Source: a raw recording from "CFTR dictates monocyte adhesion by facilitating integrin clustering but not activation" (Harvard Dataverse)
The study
The authors ask how CFTR, the chloride channel mutated in cystic fibrosis, affects monocyte adhesion and the integrins involved. Flow-chamber movies were recorded on three days, with or without the chemokine CCL2 and with 0, 10 or 50 µM CFTR inhibitor.

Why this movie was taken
It is one of many raw fields collected to compare monocyte behaviour under flow between conditions; it was not chosen for what it shows. Here there is no CCL2 (inferred from the folder label) and 50 µM inhibitor (compound and timing not recorded). The paper describes a chamber coated with P-selectin and ICAM-1. The monocyte source is not recorded for this assay. Single panel, transmitted light with DIC-like relief; nothing is labelled, so integrins cannot be seen. Dark bands at top and bottom appear to be channel walls. Flow runs right to left (inferred). 180 raw frames, 0.1 s apart (inferred), 0 to 17.9 s; about 0.97 µm per pixel (inferred), so the field is about 500 µm wide. Shear stress and time since flow began are unknown; cell density differs between fields. 'Adherence' names the assay, not each cell's behaviour. No registration or shading correction.

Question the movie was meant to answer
How do monocytes treated with CFTR inhibitor, without CCL2, behave on this coated surface under flow?

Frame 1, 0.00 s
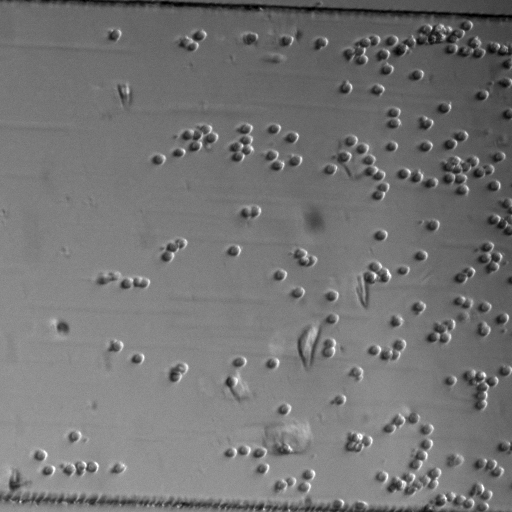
Monocytes leave blood by first being caught and then being stopped, and this chamber rebuilds both steps with two purified ligands. P-selectin binds PSGL-1 on the cell's microvilli through fast, short-lived bonds that let a cell tether and roll. ICAM-1 binds β2 integrins such as LFA-1, which hold firmly only once activated. In other work, CCL2 acting through CCR2 rapidly triggers that activation. Here CCL2 is absent and CFTR is inhibited, so the movie asks how far selectin bonds and any basal integrin activity can hold monocytes against flow. Without matched fields, it cannot isolate the inhibitor's effect.

Many monocytes are already at the coated surface, sharply focused as singles, short chains and clumps. They are round, about 10 µm across, with no obvious spreading or leading edge, as expected of cells that are rolling or recently arrested; one frame cannot tell these apart. Cells are denser toward the presumed upstream side, probably because it meets incoming cells first, though uneven loading could do the same. The clusters may reflect bound cells catching passing ones through PSGL-1–L-selectin contacts, or aggregates that arrived together. A few blurred bodies probably lie above the surface, out of focus. Movement over the next frames will separate rolling, arrested and free-flowing cells.

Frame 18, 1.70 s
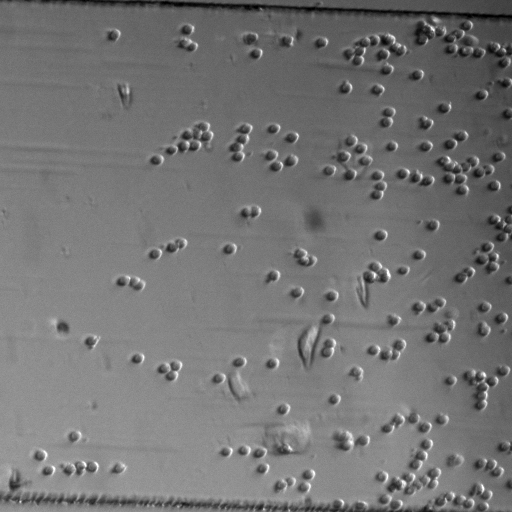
The monocytes now sort into three behaviours: passing, rolling and holding still. Their leftward drift supports the inferred flow direction. Near one wall, a motion-blurred monocyte becomes a sharply focused, slowly creeping cell within about 0.3 s, and another appears beside a chain between 0.8 and 1.1 s. Such abrupt braking fits capture through PSGL-1–P-selectin bonds, since rapid bond turnover would then permit rolling.

Rolling is uneven. One single monocyte creeps only about 4 µm in 0.6 s, then covers about 20 µm in the next second, nearly half of it in one slip between 1.5 and 1.6 s, as if its few load-bearing bonds were failing in turn. Others creep only a few micrometres. One leaves its two neighbours in place, while a moving pair turns over and draws up to a stationary cell. Two cells ahead of a chain vanish within 0.3 s, through release or because they were only passing.

Many monocytes stay put without CCL2, perhaps through basal integrin activity or multiple selectin bonds; 1.7 s cannot establish firm arrest.

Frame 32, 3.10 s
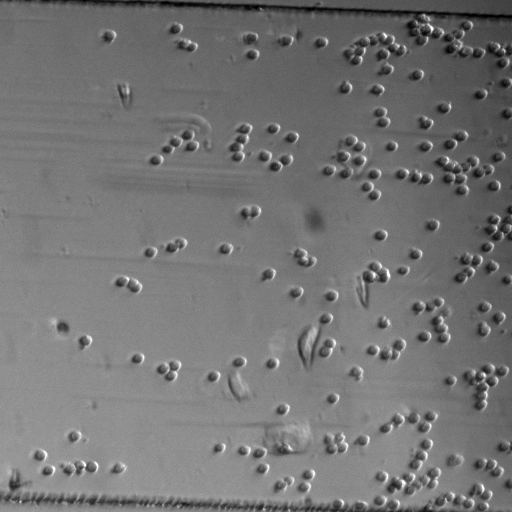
Bonding is strong enough to hold many monocytes but fails abruptly at some contacts. In the large downstream clump, about three cells still present at 2.9 s are gone by 3.1 s, replaced by curved and straight motion streaks. Fluid drag on the exposed cells, or a collision with passing ones, probably broke their few bonds together. Their neighbours stay, so adhesion seems to be set cell by cell.

Gains occur too. A compact, partly defocused aggregate settles into a flat foursome by 1.9 s and then barely moves, so contact with the coating probably slows it. Another monocyte joins an upstream cluster between 2.2 and 2.4 s. Elsewhere two cells leave their neighbours, travel about 15 µm and stop beside a downstream pair, consistent with rolling followed by cell–cell contact.

Most singles shift by 0–10 µm in 1.4 s, and many have now held position for 3.1 s. All remain round. That still cannot separate basal integrin holding from durable selectin tethering.

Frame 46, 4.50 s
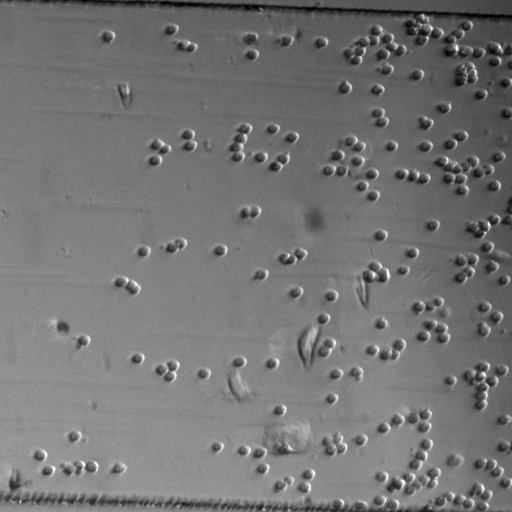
Aggregates now dominate the exchange with the flow: loosely joined monocytes are caught and moved as units. Just inside the upstream end, a blurred, elongated group of at least six cells arrives between 3.6 and 3.8 s, advances roughly 25 µm while becoming compact and sharper, then nearly stops by 4.3 s. Its contacts with the coating probably build as it turns, since each rotation offers new cells to P-selectin.

Nearby, blurred monocytes, either arrivals or residents that lifted, tumble over a clump at about 3.8 s. A tight cluster then creeps downstream while at least one neighbour stays put, suggesting that added drag overloaded some bonds.

A single is also caught straight from the flow: a streak reaches a resident monocyte at 3.8 s, emerges blurred on its downstream side at 3.9 s and is sharp and almost still there by 4.0 s. Contact may have braked it before P-selectin bonds formed. Elsewhere, two cells of a trio swing over the third between 3.8 and 4.3 s, so cell–cell bonds, perhaps PSGL-1–L-selectin, may outlast surface bonds.

Most singles hold or creep a few micrometres and remain round, so adhesion persists without added CCL2, still without demonstrating integrin-mediated arrest.

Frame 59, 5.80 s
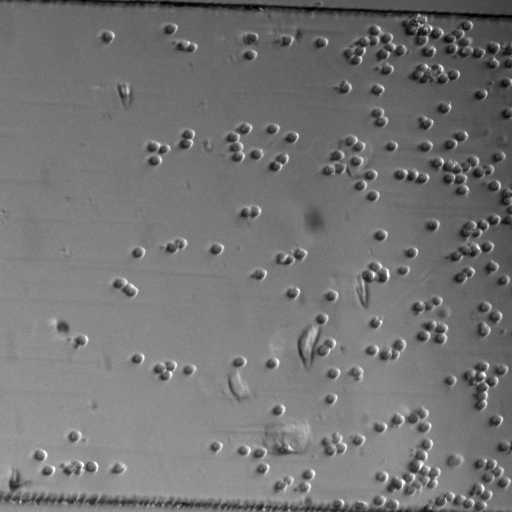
Stopping proves reversible for the large aggregate that nearly halted by 4.3 s, so that stop was a pause. It holds until about 5.0 s, then peels up and tumbles downstream, going partly out of focus as it lifts, and by 5.6 s lies flat again about 25 µm on, against a monocyte that was already there. Its trailing bonds probably failed together under drag, while cell–cell bonds kept the group intact. The resident barely moves, so it may act as an anchor, although renewed P-selectin contact could stop the group equally well.

A similar exchange happens nearer the middle: a blurred arrival joins a resident group by 4.7 s, and the downstream pair then swings into a short line with it. Another tight cluster turns over within about a cell diameter or two.

Singles are steadier. One moves about 15 µm to approach a slowly creeping trio, but most shift only a few micrometres. Adhesion thus persists through 5.8 s without added CCL2, yet the cells' round shape still leaves integrin arrest unproven.

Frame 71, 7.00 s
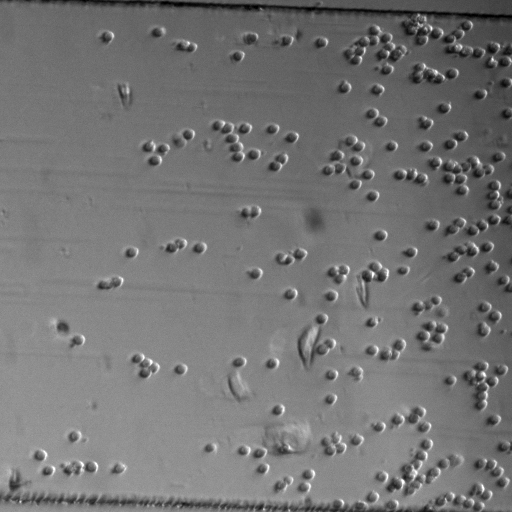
Monocyte groups now show that neither the cell–cell nor the cell–surface bond always fails first. In the middle of the channel, a blurred trio reaches a resident cluster by about 6.1 s, passes it, then rolls about 25 µm downstream, slowing as its cells come into focus, while the residents hold. These neighbours were therefore no lasting anchor. Upstream, by contrast, two monocytes peel from a compact group and stop about 20 µm away, leaving two behind, so there the cell–cell contacts gave way. A resident group farther downstream gains a cell instead: a streak reaches it at 6.1 s, and an extra monocyte stays there from 6.2 s.

Still farther downstream, a tight trio rolls about 20 µm to meet a stationary monocyte, which stays put. A pair flips end over end around 6.0 s, then creeps with its contact intact. One single blurs as it slips roughly 13 µm within 0.3 s, then nearly stops, consistent with bond failure and quick recapture by P-selectin.

Many other monocytes stay in place, still round. Immobility alone does not reveal whether basal integrins or several selectin bonds hold them.

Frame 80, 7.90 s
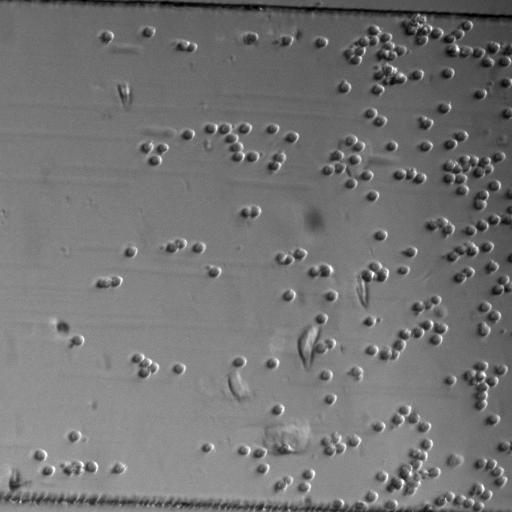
Single monocytes now reach both possible outcomes when their surface bonds fail: recapture or escape. Mid-channel, one blurs and slips over 30 µm between about 7.2 and 7.4 s, then nearly stops, consistent with new P-selectin bonds forming before the flow carries it off. Three others, including one at the downstream edge of a dense cluster, detach one by one after about 7.4 s and become streaks moving roughly 0.3 mm/s. They are not seen to stop by 7.9 s, so a resting cell here can still be released.

Groups are held longer but keep rearranging. Near one wall, an aggregate rolls to a resident clump by 7.4 s, then slows, leaving one monocyte behind on the surface. A pair turns over and meets a stationary single, while a compact upstream group unfolds into a line, perhaps because drag swung weakly bound cells around firmer contacts.

Most neighbours hold, so bond strength probably varies between cells; whether integrins contribute remains unresolved.

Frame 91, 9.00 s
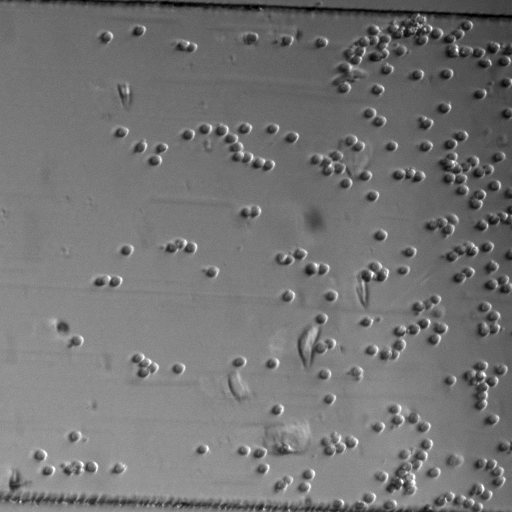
P-selectin capture probably explains why two of the three monocytes that streaked away before 7.9 s were regained. One sharpens into a round cell by 8.1 s and then creeps only a few micrometres through 9.0 s, though fast ligand turnover could yet release it. The one shed by the dense cluster runs into a resident group downstream and is held there from 8.1 s. The third, near the channel wall, keeps its roughly 0.3 mm/s speed and is carried out of the field after about 8.3 s, so bond formation during a brief contact looks like a matter of chance.

Upstream, drag tumbles an aggregate about 40 µm from its resting place. It rolls over a monocyte that had sat there since 0.00 s, and that resident is in the same spot once the group has passed, so its surface bonds withstood the contact. The group then reaches a stationary single, which also holds, and is still partly blurred at 9.0 s. Farther downstream a pair swings round and lengthens a resident chain, so surface-held cells probably help collect others through cell–cell bonds.

Most other monocytes hold or creep, still round, leaving integrin involvement open.

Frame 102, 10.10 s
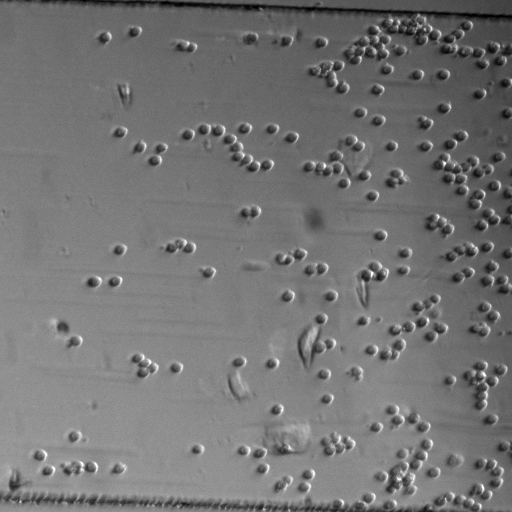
Contact with a resident monocyte now probably brakes the tumbling aggregate left partly blurred at 9.0 s. By 9.2 s it is sharp and compact beside the stationary single, and by 9.6 s it has swung downstream into a trailing line. The resident hardly moves, which supports an anchoring role through cell–cell bonds, though settling would also bring more of the group's cells onto P-selectin.

Drag reshapes other groups the same way. A row of three folds by about 9.6 s into a compact knot roughly 10 µm farther on, while a downstream cluster opens into a row. Such pivoting suggests that surface bonds are shared unevenly within each group, so that lightly held cells swing around firmer contacts.

Singles creep about 10–16 µm or less, one leaving its neighbour behind, and I see no sustained burst of detachment. A lone streak at 10.1 s is a monocyte in fast transit, of uncertain origin. Adhesion thus stays dynamic but largely retained without CCL2.

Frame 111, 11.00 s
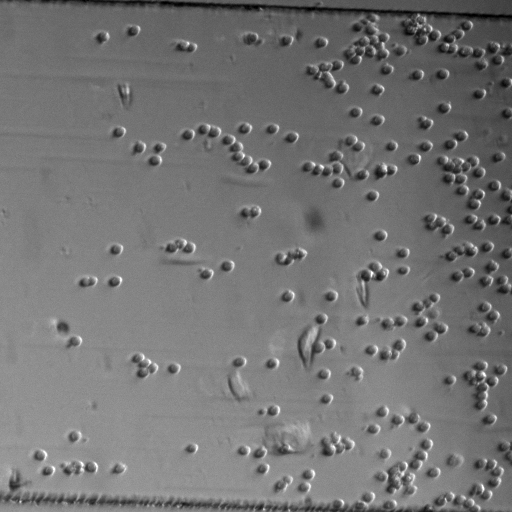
Release and recapture run side by side. The lone monocyte streaking mid-channel at 10.1 s slows and is a sharp, nearly still cell by 10.3 s, probably braked by new P-selectin bonds. Upstream of it, a passing cell stops against a resident group at about 10.5 s. Two neighbouring monocytes close by had held until then; they blur at 10.6 s and are gone from their place by 10.7 s, so a near miss or altered drag may have broken their bonds. They leave as one elongated streak at about 0.35 mm/s, still in transit at 11.0 s, so the contact between them probably survived.

At an upstream cluster, the leading monocyte appears to slip about 25 µm between 10.4 and 10.6 s, then holds alone while blurred arrivals reach the cluster's other edge. Near one wall, about three or four cells peel from a dense chain after 10.6 s and have reached residents about 20 µm on by 11.0 s, still partly blurred and tumbling.

Most monocytes still hold or creep without CCL2, so loss remains local; integrin involvement is unresolved.

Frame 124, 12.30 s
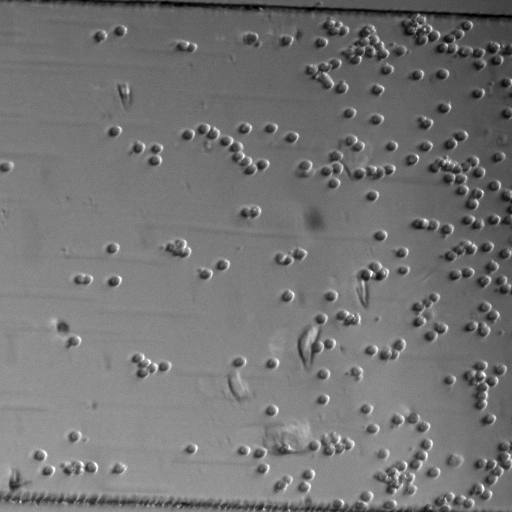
Capture, second release and capture again follow within a second. The pair torn loose at 10.7 s stops against a resident trio at 11.1 to 11.2 s, making a row of five, and then lies almost still. It slips off by 11.6 s, accelerates to roughly 0.7 mm/s and is gone from the field after 11.8 s, while the trio keeps its place. The first contact thus held for only about 0.4 s, as short-lived selectin bonds would. A second monocyte, crossing mid-channel at about 0.35 mm/s at 11.0 s, slows from 11.5 s, and is a sharp cell at the downstream edge of the field by 11.9 s.

Resident cells are not always anchors. Mid-field, a pair peels away at about 11.2 s and folds against a stationary single by 11.4 s. The group then creeps onward, and the single's place is empty by 12.3 s, so added drag probably overloaded its bonds.

Upstream, three monocytes knot together, then unfold into a row about 20 µm on, leaving their neighbour behind. Near one wall, the cells that lifted at 10.7 s keep tumbling until about 11.6 s and settle roughly 30 µm farther on as a group of four.

Most singles hold or creep, still round; integrin involvement remains unresolved.

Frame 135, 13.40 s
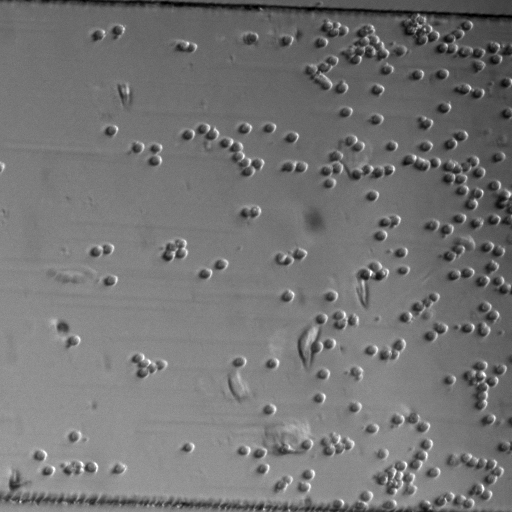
Monocytes that seemed held keep giving way, and contact with another cell can end in either recapture or release. Upstream, the leading pair of a row blurs by 12.7 s, leaves two neighbours behind and slides about 30 µm in roughly 0.3 s. It stops by 13.0 s beside a single that stays put, so the cell–cell bonds linking the row probably broke while those within the pair survived.

Downstream, a blurred monocyte appears at a cluster's edge by 12.6 s and forms a pair with another single by 13.2 s; it was probably shed by the cluster, though it may have been passing. Nearby, contact works the other way. A monocyte streaks past one resident at 13.0 s and runs up against a pair that had held until then, making a trio by 13.2 s. At 13.4 s all three are gone in one long streak with several bodies in it, so the newcomer's impact and added drag probably broke the pair's bonds. Their fate is open.

The monocyte caught at the downstream edge has crept about 6 µm and is leaving view, which fits slow rolling better than arrest. Most others hold or creep, still round, so a basal integrin contribution remains unproven.

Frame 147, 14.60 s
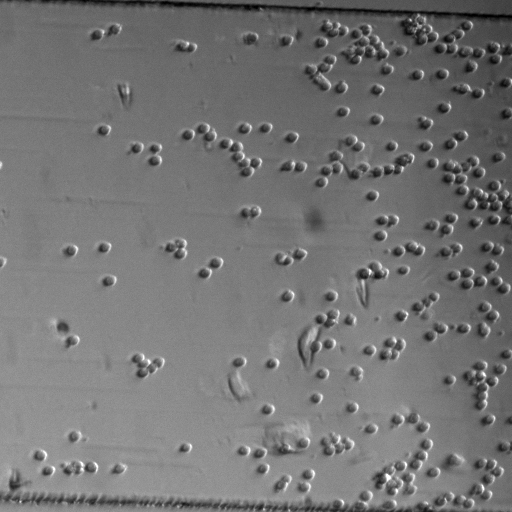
Aggregates now show how surface-held monocytes can collect cells shed upstream. Near the upstream end, the trailing pair of a group of four lifts over its two partners at 13.4 to 13.5 s, pauses beside them until about 14.0 s, then tumbles on and by 14.4 s lies against a single about 50 µm from its start, forming a row that persists at 14.6 s. The partners hold throughout. Similarly, three cells of a chain fold into a knot by 14.2 s, leave one neighbour behind and join the end of a resident row by 14.6 s. Cell–cell bonds probably help, though slowing also gives P-selectin time to bind. A dense clump entering by 13.8 s flattens among residents.

The three-cell streak of 13.4 s was probably caught at least in part: it travels downstream at about 0.3 mm/s, then at least one sharp cell sits at the field edge from about 13.8 s and barely moves. Mid-channel, a leading cell slips nearly 20 µm from its partner between 13.6 and 13.8 s and then creeps. A foursome sheds a monocyte around 13.9 s that I do not see stop.

Near one wall, chain-end cells are blurred and tumbling at 14.6 s, their fate open. Most others hold or creep, still round.

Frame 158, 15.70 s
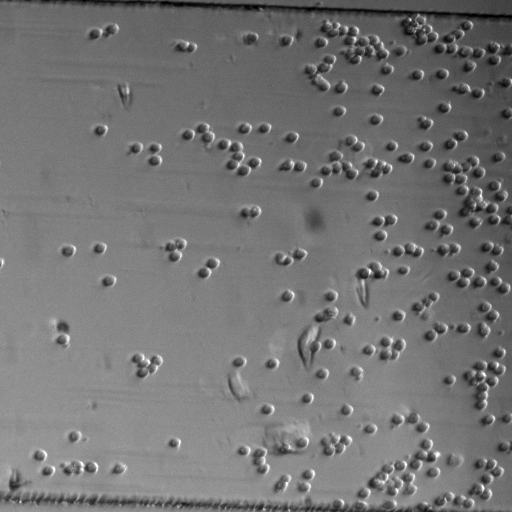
The mid-channel row that had just collected upstream arrivals proves only a temporary resting place. Its upstream cells blur and swing over their neighbours at about 15.3 s, forming a compact knot by 15.5 s and leaving one monocyte behind. Drag probably broke the trailing surface bonds first, so the lifted cells pivoted around those still held by P-selectin, while cell–cell contacts kept most of the group together. Farther upstream, a dense cluster begins folding in the same way and is still overlapping at 15.7 s.

The tumbling chain-end cells near one wall are kept: they roll on through 15.4 s and by 15.7 s lie sharp against the next resident chain, about 30 µm from where they lifted. Nearby, another monocyte fills the gap between two residents by 15.2 s and stays, consistent with capture.

Several singles roll 10–16 µm in 1.1 s, but most others barely move and remain round. Without CCL2, adhesion thus continues to slip and re-form locally, and any integrin contribution is unresolved.

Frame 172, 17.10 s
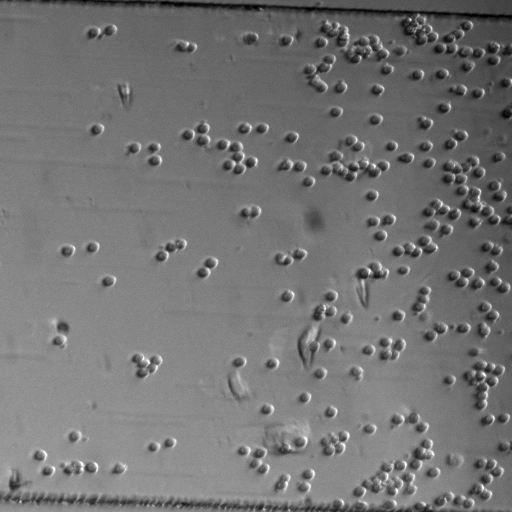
Drag keeps moving monocytes between groups, and resident neighbours again coincide with recapture. The dense upstream cluster left overlapping at 15.7 s unfolds downstream: by 16.2 to 16.4 s about three of its cells lie in a row against a resident trio that hardly moves. Beside the trio, a pair holds until about 16.3 s, then tumbles, blurs at 16.6 s and by 16.7 s sits on the upstream end of a stationary row of three, about 20 µm on. Mid-channel, the compact knot opens and bridges to the next row. Cell–cell bonds probably help stop these groups, though renewed P-selectin contact could suffice.

A chain of three shows uneven holding within one group: its two upstream monocytes swing about 10 µm while the leading one barely moves, as if pivoting on firmer surface bonds.

Singles still exchange with the flow. One appears on the downstream side of a resident single at 16.9 s and is still beside it at 17.1 s, consistent with capture; another, upstream, holds until 16.9 s and is a moving blur at 17.1 s, its fate open. Most remain round and nearly still, with integrin involvement unresolved.

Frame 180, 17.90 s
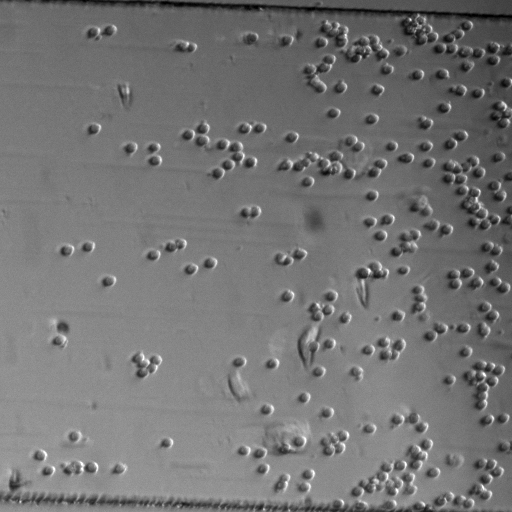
Monocytes end the movie as they began it, held by adhesion that persists but keeps slipping. The blurred upstream cell at 17.1 s appears to have been caught: a sharp monocyte now rests about 15 µm on. In the dense mid-channel cluster, several cells fold over by 17.5 s, tumble downstream and by 17.8 s bridge to a pair that stays put, again suggesting that cell–cell bonds help renewed P-selectin binding. Nearby, a group pivots on its nearly stationary leading cell, while a foursome knots, lifts and is still tumbling at 17.9 s.

Downstream, one monocyte swings about 20 µm past its neighbour at 17.4 s and stops ahead of it. The single caught at 16.9 s creeps away from its partner and is lost between 17.5 and 17.7 s, so its tether lasted well under a second, as expected of selectin bonds that integrins have not yet reinforced.

Over 17.9 s without CCL2, inhibitor-treated monocytes therefore roll, pause, regroup and sometimes escape, while many barely move and remain round, and more cells are in view at the end than at the start. This fits selectin tethering with possible integrin help, basal or triggered by P-selectin itself, but neither that contribution nor the inhibitor's effect can be judged without matched fields.

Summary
P-selectin and ICAM-1 offer monocytes two ways to resist flow: fast PSGL-1 bonds that allow tethering and rolling, and β2-integrin bonds that hold firmly only once activated. Many cells were already bound at 0.00 s. Within 1.7 s they separated into passing, rolling and stationary cells. Bonds then failed and re-formed locally: about three cells left a clump by 3.1 s, a large aggregate paused, peeled up and resettled by 5.6 s, and singles slipped and were recaptured (7.4, 8.1, 11.9 s) or left the field (after 8.3 s). One pair was torn loose at 10.7 s, caught beside residents at 11.2 s and lost again by 11.8 s. Groups repeatedly pivoted, shed cells and stopped beside residents, probably helped by cell–cell bonds. Of 104 monocytes that could be followed from start to end, 68 moved less than 3 µm and 17 moved 20 µm or more, the farthest nearly 90 µm; fast cells are harder to follow, so this favours holders. The field gained cells: recognisable monocytes rose by about a fifth (173 to 211, undercounted in clumps), most of all in its upstream quarter, so arrivals outran losses.

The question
Partly answered. Without CCL2, these inhibitor-treated monocytes show prolonged holding, slow rolling, slip with recapture, occasional escape and movement as groups, with a net gain of cells in view. Holding for 17.9 s makes firm arrest plausible for some cells, but durable selectin bonds or nonspecific sticking remain possible, and integrins are not visible. P-selectin alone could also contribute to integrin holding: in neutrophils it activates β2 integrins near engaged PSGL-1 within a second (PMC9692129). Short fields from the same day give context, not proof. Over 2 s, about 81% of cells here moved less than 2 µm, against 37–58% in two sparser fields under the same conditions, 50–58% in two untreated sparse fields without CCL2, and 96% in one similarly crowded field with CCL2 and inhibitor. Holding thus differs between fields of one condition about as much as between conditions, so no inhibitor effect can be read from them. In related work, monocytes lacking CFTR activate integrins normally but fail to cluster them (PMC13685610), so an effect might show mainly after CCL2. Density-matched fields with 0, 10 and 50 µM inhibitor, with and without CCL2, and known shear are needed.

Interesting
First, neighbours differ sharply: many singles barely move while others roll at 3 to 5 µm/s. This could reflect subsets differing in PSGL-1 or integrin activity, damaged cells or uneven coating. I am confident of the difference, not its cause. Tracking with viability and CD14/CD16 labels, β2-blocking antibody and uncoated controls would test it.

Second, moving cells often stop beside residents, several just on the downstream side of the cell they passed (2.4, 4.0, 16.9 s), suggesting secondary capture. Contact can also release cells: a newcomer reached a held pair by 13.2 s and all three were swept off at 13.4 s. Isolated and touching cells held about equally well over 2 s (roughly 80% each), so neighbours may help catching without clearly strengthening holding. Dense fields make chance contacts likely. Compare stops with randomised positions, vary density and block L-selectin or PSGL-1.

Third, many groups tumble intact or pivot around one cell, so cell–cell bonds sometimes outlast surface bonds, yet an aggregate rolled right over one resident without moving it (7.4–8.8 s). Attached platelets or pre-existing aggregation could contribute. I am confident of the pivoting, unsure of the adhesive. CD41 staining, inspection of the cells before loading and blocking antibodies, with and without inhibitor, would help.

